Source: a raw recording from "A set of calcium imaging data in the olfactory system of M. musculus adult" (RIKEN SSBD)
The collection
In vivo two-photon GCaMP imaging of the adult mouse olfactory system, made to compare activity during nasal airflow (natural breathing, artificial sniffing or continuous flow) and during odors at several dilutions. This is one of many recordings and was not chosen for its content. Related trials use benzaldehyde or valeraldehyde with periodic or continuous airflow; two share this caption.
What is filmed: olfactory bulb of a living mouse, mitral/tufted cells (dendrites in glomeruli, inferred). The GCaMP variant is not recorded. Inferred from the file label: benzaldehyde 1:100 and periodic airflow, one artificial sniff per 0.6 s. Odor onset at about 54 s is inferred from other trials' signals; stimulus times are not recorded. Both panels show the same 509 x 24 µm strip, 0.66 µm per pixel (enlarged 3x). Top: fluorescence, fixed contrast, gamma 0.8, lightly smoothed. Bottom: dF/F against the mean of 47-52 s, 4 µm blur, offset not subtracted: black no change, red +30%, yellow +80%, white +150% or more, blue -25%, cyan -50%. 207 frames, 0.106 s apart, each the mean of 3 scans, cover 47.0-68.8 s of 76 s. No motion or bleaching correction.

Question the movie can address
Does fluorescence change over time during the sniff cycles and around the inferred odor time, and where along the strip?

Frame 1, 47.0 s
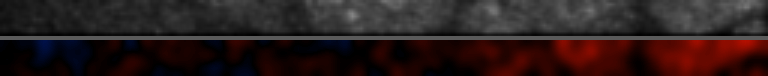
The mitral and tufted cells, the output neurons of the olfactory bulb, are being watched in a living mouse, probably through their dendritic tufts in a row of neighbouring glomeruli. From other work, each glomerulus collects axons from nose sensory neurons sharing one odorant receptor; their glutamate depolarizes the tufts, calcium enters, and GCaMP brightens, while periglomerular and granule cells feed inhibition back. Sensory neurons can also respond to the pressure of air itself, so even odorless sniffs can drive the bulb rhythmically. The experiment asks how that airflow drive combines with benzaldehyde, inferred to arrive at about 54 s, while artificial sniffs come every 0.6 s.

Odor is presumably still absent, yet the tissue is not uniformly at rest. The neuropil shows hazy brighter patches about the size of glomeruli, separated by darker gaps, with no clear cell bodies. Toward the brighter end of the strip, two or three patches sit about 5-15% above their own 47-52 s average, the endmost one highest, while the dimmer half scatters around zero, within noise. Those patches may be at the peak of a sniff-driven calcium transient, or declining from earlier activity; brain motion could also contribute. One frame cannot separate these, but repetition at 0.6 s would favour airflow.

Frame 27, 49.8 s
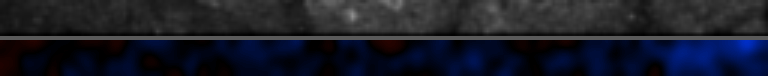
The endmost glomerular tufts are already cycling with the sniffs before the inferred odor time. Their calcium peaks at 47.6, 48.2, 48.8 and 49.3 s and bottoms out about halfway between, each swing running from roughly 13% above average to 13% below. The interval is 0.6 s, the artificial sniff period, so each sniff probably excites sensory neurons by air pressure, with calcium clearing before the next. In other work, odor-free sniffing entrains sensory axons and mitral/tufted cells, thought to be partly through mechanosensation (PMC7378796). In a companion trial with continuous airflow the same glomerulus shows no such rhythm, which favours pulsed air over heartbeat or an internal rhythm.

Neighbours rise and fall nearly in step but less strongly: about 8% in the glomerulus bordering the mid-strip, about 3% in the mid-strip, and about 1% in the dim half. Airflow drive is therefore graded from glomerulus to glomerulus, perhaps because their receptors differ in pressure sensitivity. The bright spot in the mid-strip neuropil stays in place through the cycle, which argues against sideways brain movement but not against small sniff-locked focus shifts.

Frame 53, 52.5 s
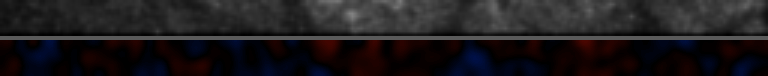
The endmost tufts keep following every sniff, unchanged in strength. They peak at 50.0, 50.6, 51.2, 51.8 and 52.4 s, each time near 10-14% above average, and fall to about 11-14% below in between. Neighbouring glomeruli move with them more weakly, as before. Such even 0.6 s beats show no sign of fatigue, so airflow is a steady background drive on which odor will be superimposed.

A separate event occurs in the dim half. At 50.2 s a thin, oblique process and a small body at its end brighten sharply for one or two frames, and are mostly back to rest by 50.7 s, while the surrounding neuropil barely changes. This is probably a brief spike-driven calcium rise in one cell and its dendrite, unrelated to the other glomeruli. Fixed landmarks elsewhere argue against sideways motion, though a local focus shift remains possible.

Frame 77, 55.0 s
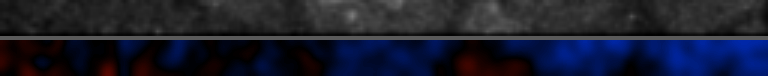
The tufts at the brighter end keep cycling with airflow right through the inferred odor time, with no visible odor effect for about a second. The endmost glomerulus peaks at 53.0, 53.6, 54.2 and 54.8 s, near 10-14% above average, and by 55.0-55.1 s it is back at about 12% below, an ordinary trough in both depth and timing.

One glomerulus now departs from the pattern. It had always risen and dipped with its neighbours, and should be near its own trough at 55.0 s; instead it sits slightly above average (about 3%, more in its brightest part) and stands out against them. This may be the start of odor excitation there. The mid-strip neuropil and the patch beside the endmost glomerulus dip slightly more than usual, by only a few percent, so inhibition is not needed to explain it. One frame of such a small difference could still be chance. The dim half shows only noise, with no clear odor response yet.

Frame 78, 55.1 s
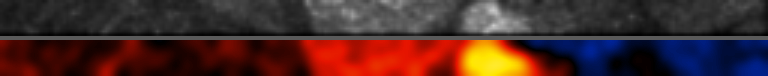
Benzaldehyde has probably reached the sensory neurons, and the tufts now respond in a glomerulus-specific way. Within about 0.1 s, the glomerulus that stayed slightly raised at 55.0 s jumps to about 80-100% above its average, several times any earlier airflow fluctuation, so its small lead was more likely the start of excitation than an ordinary trough. Such a steep rise fits a synchronized glutamate volley, probably carried by one sniff, that makes mitral and tufted cells spike and admit calcium.

The mid-strip neuropil swings from about 5% below average to about 30% above, with a sharp edge that fits a glomerular border. Beyond it, the dim half rises only about 5-10%, which could be weak activation or scattered light.

The endmost glomeruli are about 10% low, but they are half a cycle past their last airflow peak at 54.8 s, so this is their ordinary sniff trough and gives no evidence of lateral inhibition. Strong excitation in one glomerulus beside an unaffected neighbour argues against a focus shift and suggests receptor-specific input.

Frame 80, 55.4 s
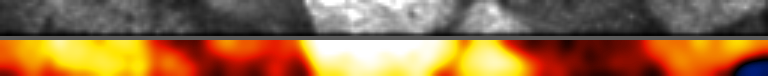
The odor volley now recruits glomeruli one after another, each with its own delay. The tufts of the early glomerulus have nearly levelled off at about 100-110% above average, while the large mid-strip glomerulus climbs steeply through 80-90% at 55.3 s to about 130-150% at 55.4 s, where the display nears saturation. A broad glomerulus in the dim half stays near baseline until 55.3 s, then jumps to roughly 80-100% within about 0.1 s. Its late, abrupt start argues against scattered light from the mid-strip.

The endmost glomerulus starts slightly before it, reversing from about 10% below average to 50-60% above, apart from one corner that remains low. This burst peaks 0.6 s after its last airflow peak, so in this glomerulus odor seems to amplify the same sniff phase that airflow already drove.

These starts span roughly 0.3 s, half of one 0.6 s sniff. Differences in receptor affinity, rising odor concentration and local inhibition could stagger them. Tissue between responders rises little, which supports separate glomerular inputs over a global focus shift.

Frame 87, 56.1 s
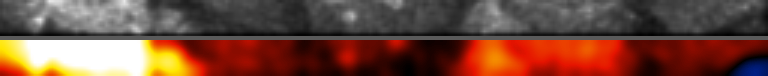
The glomeruli now answer repeated sniffs, each with its own phase, and one drops out after a single burst. The tufts of the early glomerulus dip to about 50% above average at 55.6 s, return to about 110% at 55.9 s, then fall again. The endmost glomerulus follows in step between about 20% and 60%. The broad glomerulus in the dim half saturates at 55.5-55.6 s, sinks to about 50%, and saturates again at 56.1 s. These repeats, about 0.6 s apart, strongly favour sniff-locked odor input, with calcium clearing between volleys.

The large mid-strip glomerulus behaves differently: it collapses from over 150% at 55.6 s to near baseline by 56.1 s without a second rise. Periglomerular or granule-cell inhibition, or reduced transmitter release from sensory axons, could block its next volley; a delayed response remains possible.

The tissue between the early and endmost glomeruli, earlier read as nearly unresponsive, reaches 30-40%, probably a weak, late-phase glomerulus.

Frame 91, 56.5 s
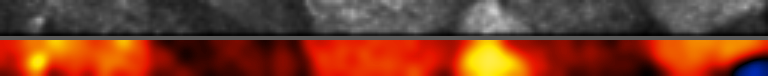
The mid-strip glomerulus was not silenced after one burst, as I had suggested; it skipped a sniff and now answers again. Its tufts lie at or slightly below average until 56.4 s, then jump to about 35-40% at 56.5 s, filling the same sharp-edged territory. A strong first burst may have recruited periglomerular inhibition or depressed sensory-axon release, which then partly wore off, although weaker sensory input on that sniff could also explain the gap. One frame cannot show how large this second response will be.

Its neighbours keep their phases. The early glomerulus turns up from about 40% at 56.2 s to about 100% at 56.4 s, and the endmost from near average to about 60%, both roughly 0.6 s after their previous rise. The broad glomerulus in the dim half does the opposite, decaying from saturation to about 50%, as does the weak late-phase tissue between the other two. Opposite, repeating phases fit sniff-locked input with glomerulus-specific delays, and argue against a global focus shift.

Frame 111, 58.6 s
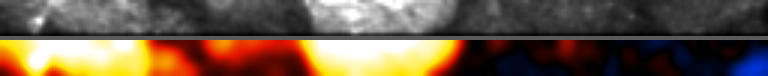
The odor-driven glomeruli stay locked to the sniffs, but they now differ in how reliably each sniff drives them. After its missed sniff, the mid-strip glomerulus answers every one, unevenly: it bursts to about 135% at 56.8 s, makes only a small bump near 95% at 57.3 s on top of calcium that had not cleared, falls to about 15-20% at 57.8 s, reaches about 75% at 58.0 s, and bursts to about 125% at 58.6 s. The broad dim-half glomerulus meanwhile reaches about 140% on each of these sniffs, so odor was delivered every time. The weak beats are therefore local, probably from depressed or adapting sensory-axon release or from inhibition within the glomerulus. In other work, glutamate input itself adapts or facilitates across successive inhalations, differently by glomerulus and odor (PMC8059884). A small patch between the two also weakens at 57.9-58.0 s, suggesting shared input or scattered light.

The early and endmost glomeruli still rise in the opposite phase (57.1, 57.7 and 58.3 s). The early one declines with each sniff, from about 75% through 65% to 53%, while the endmost holds near 50%, so the fall probably reflects adaptation in that glomerulus. At 58.6 s the endmost is near average, as at 56.8 s; the early glomerulus also reaches zero, lower than before because its whole response has shrunk. Neither needs lateral inhibition from the mid-strip burst.

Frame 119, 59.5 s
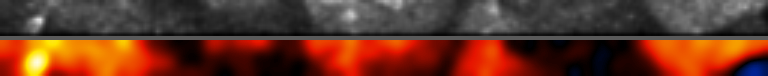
The glomeruli run through one more sniff cycle, and their responses to repeated odor now diverge. Tufts in the broad dim-half glomerulus fall to about 55% at 58.9 s, burst to nearly 140% again by 59.1-59.2 s, then decay to about 50%, with no visible loss of drive. The mid-strip glomerulus starts this sniff from about 57% and reaches only about 90-95%, before falling to about 25%. This is an intermediate beat, so it does not simply alternate full and skipped bursts; partial recovery from inhibition or depressed sensory-axon release is plausible.

In the opposite phase, the early glomerulus reaches only about 30-40%, whereas the endmost still reaches about 50%. Its decline therefore looks glomerulus-specific rather than due to weaker odor delivery. Both return near average at 59.2 s despite the smaller mid-strip burst, which favours an ordinary trough over lateral inhibition from that glomerulus.

A compact spot at the edge of the dim-half glomerulus stays well above 100% as surrounding tufts decay. It is about 10 µm across, with an oblique process running into the glomerulus, at the place where a single cell lit up alone at 50.2 s. It is probably the cell body of a juxtaglomerular neuron, perhaps a tufted cell, which clears calcium more slowly than thin dendrites or keeps firing between sniffs.

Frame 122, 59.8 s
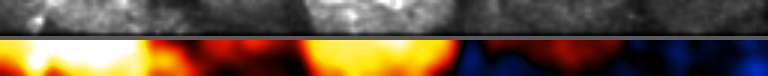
A new odor volley switches activity back to the late-phase glomeruli, and the 0.6 s rhythm holds. Tufts in the broad dim-half glomerulus jump from about 50% at 59.6 s to about 140% at 59.7 s, one sniff after their last burst. The mid-strip tufts climb from about 20% to 60%, then about 80% by 59.8 s. This second intermediate beat in a row peaks slightly below the last, but it starts from a lower trough, so the calcium added by the sniff is larger (about 60 against 35 percentage points); synaptic drive has probably partly recovered while less leftover calcium adds to the peak.

The small patch bordering the dim-half glomerulus joins it at about 60-70%, with distinct textured processes, which favours its own input over scattered light.

The endmost glomerulus decays from about 50% to just below average, and the early one follows. Both are already falling at 59.6 s, before the others rise, so calcium clearance after their own volley explains this better than inhibition triggered by the new burst, although inhibition could deepen the trough.

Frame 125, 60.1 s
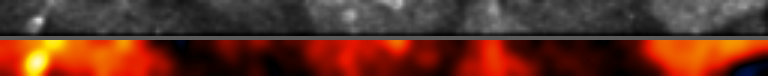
The rhythm swings back to the opposite-phase glomeruli, with the endmost leading. Its tufts rise from just below average to about 20% at 59.9 s and 55% at 60.0 s, then begin to fall, still one sniff after their last burst. The early glomerulus is still slightly low at 59.9 s and reaches only about 30%, strongest in a narrow band. This continued weakening beside a steady neighbour supports local adaptation, perhaps from receptor desensitization or presynaptic inhibition.

The late-phase glomeruli decay together: the broad dim-half tufts go from about 135% to 40-45%, the mid-strip from about 80% to 20%. The mid-strip therefore peaked at 59.8 s, again below its largest bursts. The endmost tufts start rising while both are still high, so any inhibition from those bursts does not block this volley.

The compact dim-half spot stays above 100%, again suggesting slower calcium clearance or continued spiking there.

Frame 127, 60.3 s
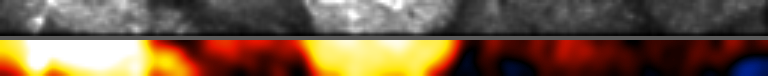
The next odor volley reaches the late-phase glomeruli about 0.6 s after the last, and the broad dim-half and mid-strip tufts rise together. The dim-half tufts climb from about 40% to 75% at 60.2 s and 140% at 60.3 s; the mid-strip tufts go from about 20% through 50% to 100%. At odor onset the mid-strip led by about 0.15 s, but since its second burst the two have risen within 0.05 s of each other, so the head start belonged to the first volley alone. Adaptation or presynaptic inhibition after that large first burst could have slowed its recruitment. This burst is larger than the last one, so mid-strip drive is still changing from sniff to sniff.

The bordering patch rises in step with the dim-half tufts to about 65%, only smaller, which fits a weaker branch of the same input or a glomerulus with the same delay. The endmost and early tufts finish decaying to near average. The endmost had begun falling before this volley, favouring calcium clearance, with inhibition perhaps hastening it.

The compact spot brightens by about a third while surrounding tufts brighten by about 70%, so it too receives the volley, on top of calcium left from earlier sniffs.

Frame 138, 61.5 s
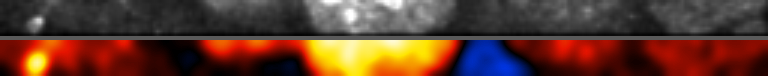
The odor rhythm ends here, while the sniffs go on. The endmost tufts peak at about 50% at 60.7 s and the broad dim-half tufts near 140% at 61.0 s, both on schedule. The next endmost peak then comes late and small: its tufts sit about 15% below average at 61.2-61.3 s and reach only about 18% at 61.5 s, 0.9 s after the last peak. The dim-half tufts fall to about 20%, below their earlier troughs, without a new rise. Odor has probably left the air, leaving weaker airflow drive; one late or weak sniff is still possible.

The endmost corner switches at the same moment. It had stayed below average through the odor volleys, but between 61.1 and 61.3 s it swings from about 14% below to 18% above, with a sharp edge, while the main endmost tufts are low; by 61.5 s it is fading. It is probably a separate glomerulus, released from suppression during the odor.

The mid-strip tufts reach about 120% at 61.1 s and then clear slowly, still near 80% at 61.5 s, where earlier bursts had lost most of their calcium within 0.4 s. Prolonged sensory input or lifted inhibition could explain it. The early glomerulus sinks to about 17% below average, below its earlier troughs, which fits lost drive or lasting inhibition. The compact spot still decays more slowly than nearby tufts.

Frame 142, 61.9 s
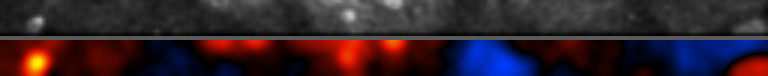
Strong odor drive has probably ended, and the remaining tuft calcium is now clearing. The mid-strip tufts lose their prolonged burst smoothly, from about 75-80% to roughly half that by 61.7 s and 10-15% by 61.9 s. Two bright spots within them stay higher, perhaps thick dendrites or cell bodies that clear calcium more slowly. The broad dim-half tufts settle near baseline without another volley, about 0.9 s after their last burst. One late sniff now explains this less well than odor removal. The compact spot there still holds about 70-85%.

The endmost glomerulus drops from about 18% above average to 10% below, a swing the size of its pre-odor airflow rhythm, while the early one stays about 20% low; lost odor drive or persistent inhibition could do this. The endmost corner dips to average at 61.6-61.7 s and brightens again to about 22% by 61.9 s, 0.6 s after its first rise. It is therefore following the sniffs, as a separate glomerulus released from suppression would; sniff-locked tissue motion is less likely, because neighbouring landmarks stay fixed.

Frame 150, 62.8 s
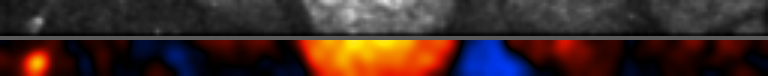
The mid-strip glomerulus fires again after its calcium had cleared, so my view that strong drive had ended was wrong for this glomerulus. Its tufts sink slightly below average by 62.2-62.5 s, rise to about 13% at 62.7 s and reach about 50% by 62.8 s, more in their brightest part, filling the whole sharp-edged territory. The broad dim-half tufts manage only about 10-15% at 62.4-62.5 s. Residual odor reaching a more sensitive receptor, or rebound from inhibition, could explain such a selective burst.

Airflow also continues: the endmost tufts peak at 62.2 and 62.7 s, one sniff apart, at about 12-17% above average. The corner peaks at 61.9 and 62.5 s, each about 0.2 s before those tufts, so it looks like another sniff-driven glomerulus with its own delay rather than an opposed one. Before odor the two had risen almost together, so the odor seems to have left the endmost tufts responding later in the sniff.

The early glomerulus stays about 20% low, with almost none of its former sniff rhythm, which favours local suppression over lost airflow. The compact spot rebrightens with its oblique process at 62.4-62.5 s, together with the weak dim-half rise, suggesting renewed firing rather than slow clearance alone.

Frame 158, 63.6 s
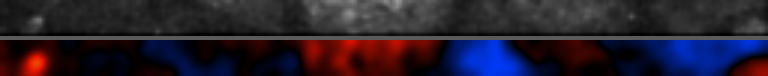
The mid-strip glomerulus is still following the sniffs, but this volley is weaker, as expected if residual benzaldehyde is washing out. Its tufts peak near 50% at 62.8-62.9 s, drop to about 10-15% by 63.1-63.2 s, rise to about 35% at 63.4 s, 0.6 s after the last peak, and are falling again at 63.6 s. A single rebound from inhibition explains this repeat less well, though declining excitability or renewed inhibition could also shrink it. The broad dim-half tufts stay near baseline, so only the mid-strip input still drives a large response.

The endmost tufts keep their small airflow rhythm, about 10% above average at 63.3 s between troughs 12-15% below. The corner peaks at 63.2 s and is rising again by 63.6 s, still leading the endmost tufts by about 0.15 s, so the two follow the same sniffs with different delays. The early glomerulus stays about 20% low through every phase, indicating lasting suppression or lost drive. The compact spot fades smoothly to about 35%, without clear refiring.

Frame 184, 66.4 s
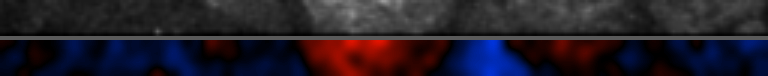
The mid-strip glomerulus answers each sniff with a volley that is, overall, fading. Its tufts peak at 64.1, 64.6, 65.3, 65.8 and 66.4 s, at about 17%, 26%, 17%, 12% and 11% above average, returning to or below baseline between. The 64.6 s volley is the one exception to the decline. The peaks fall about 0.2-0.3 s after the nearest airflow phase of this glomerulus before odor, the same late phase it had during odor, so residual benzaldehyde carried in by each sniff is a better guess than airflow alone; lasting inhibition that delays the airflow response is an alternative.

The endmost tufts keep an airflow rhythm, from about 15% below average to only 2-5% above, so sniffs continue while its mean is slightly lowered. The corner peaks at about 16-20% each sniff, and its lead over the endmost tufts shrinks to about 0.1 s, as though the endmost delay is recovering. The early glomerulus is still low but begins to lift, from about 20% below average to peaks near 12-14% below, with a faint sniff rhythm returning; such recovery fits wearing-off suppression or adaptation better than bleaching.

The compact spot fades almost to baseline with little sign of rebound, suggesting slow calcium clearance as firing stops. The broad dim-half tufts stay silent, slightly below average.

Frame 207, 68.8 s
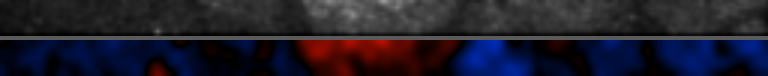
The mid-strip glomerulus settles into a small rhythm that follows every sniff. Its tufts peak at 67.0, 67.6, 68.2 and 68.8 s, at about 15%, 11%, 10% and 8% above average, with troughs 7-9% below. The interval is 0.6 s, and the swing is still about three times its pre-odor airflow rhythm. It also keeps the late phase it had during odor, about 0.2 s behind the endmost tufts, whereas before odor they rose nearly together. Lingering low odor is therefore likelier than airflow alone, though a lasting change in local inhibition or excitability could also enlarge and delay the response.

The endmost glomerulus is returning to its pre-odor state: its peaks climb from about 4% to 13% above average at 68.6 s, and the corner now leads it by only about 0.07 s. The delay left after the odor has thus nearly worn off.

The early glomerulus recovers as well, from about 15-20% below average at 66.5 s to a sniff rhythm between roughly 2% and 16% below. Its return over about 7 s, with sniff drive reappearing in it, favours suppression or adaptation that is wearing off; bleaching would not reverse, though slow focus drift could contribute. The broad dim-half tufts show no new volley.

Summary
Each glomerulus pools sensory axons that share one odorant receptor. Their glutamate depolarizes mitral/tufted tufts, and GCaMP reports the resulting calcium entry; local inhibition and sensory adaptation can reshape each volley. Before odor, the endmost tufts followed every 0.6 s sniff, swinging about 13% above and below average, with weaker, nearly synchronous swings in their neighbours; air pressure on sensory neurons is the probable drive. From 55.0-55.4 s, glomeruli were recruited in sequence within half a sniff: the early one first, then mid-strip, endmost and broad dim-half. Until about 61 s they burst mostly every 0.6 s in two opposed phases, the early and endmost tufts peaking while the dim-half and mid-strip tufts decayed. Reliability differed: the dim-half burst strongly on all ten sniffs, the mid-strip missed one and varied, the early glomerulus weakened from about 110% to 15-30%, and a corner beside the endmost tufts was held slightly below average. At about 61 s odor probably ended: bursts stopped, while the corner jumped above average and resumed a sniff rhythm. The mid-strip fired again (62.8 s, about 50%), then followed each sniff with shrinking volleys to 68.8 s. The early glomerulus fell about 20% below its pre-odor average and partly recovered by the end.

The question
The movie answers it clearly. Fluorescence follows the sniff cycle before, during and after the odor, with a steady 0.6 s period. Before odor, modulation is strongest in the endmost glomerulus (about 13%), weaker toward mid-strip (about 3%) and almost absent in the dim half. A companion trial with continuous airflow lacks this rhythm before and after odor, which supports pulsed air as its cause. Around the odor, fluorescence rises sharply about 1 s after the inferred onset, in discrete territories, with little change in some tissue between them (55.1-55.5 s). Odor also changes timing: mid-strip and dim-half bursts come about half a sniff after the early and endmost ones. Stimulus times are unrecorded, so exact latency remains inferred. Structures stayed in place to within about 1 µm, but focus shifts could still affect the smallest changes.

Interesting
1. The mid-strip glomerulus misses its second sniff (56.1 s) and weakens on others (57.3, 58.0 s) while the dim-half one bursts fully. The miss recurs in another periodic and a continuous-airflow benzaldehyde trial, so it is reproducible. It could mean depressed or adapting sensory-axon release, or local inhibition; in other work, glutamate input to these tufts itself changes across inhalations (PMC8059884). Image glutamate or sensory axons together with tufts, with GABA-B receptors blocked.

2. After odor, the mid-strip keeps a sniff rhythm about three times its pre-odor size and at its late, odor-like phase. This could be residual benzaldehyde at a sensitive receptor, or altered inhibition reshaping the airflow response. The phase is well supported, its cause is not. Measure odor in the nose with a photoionization detector and add odor-free trials of the same length.

3. The early glomerulus responds first, weakens, drops about 20% below average at 62-64 s, and recovers to about 10% below by 67-69 s as its sniff rhythm returns. This suggests lasting suppression or adaptation of its baseline drive. The recovery argues against bleaching; focus drift may contribute. Repeat with a calcium-insensitive reference dye and longer recovery.

4. A compact spot about 10 µm across, with a process entering the dim-half glomerulus, flashes alone at 50.2 s, responds to odor, and outlasts the surrounding tufts (59.5, 61.9 s), fading almost to baseline by 66.4 s. It is probably a juxtaglomerular cell body that clears calcium slowly or keeps firing. The slow decay is fairly sure, the cell type is not. Combine targeted patch recording with a z-stack and faster imaging.

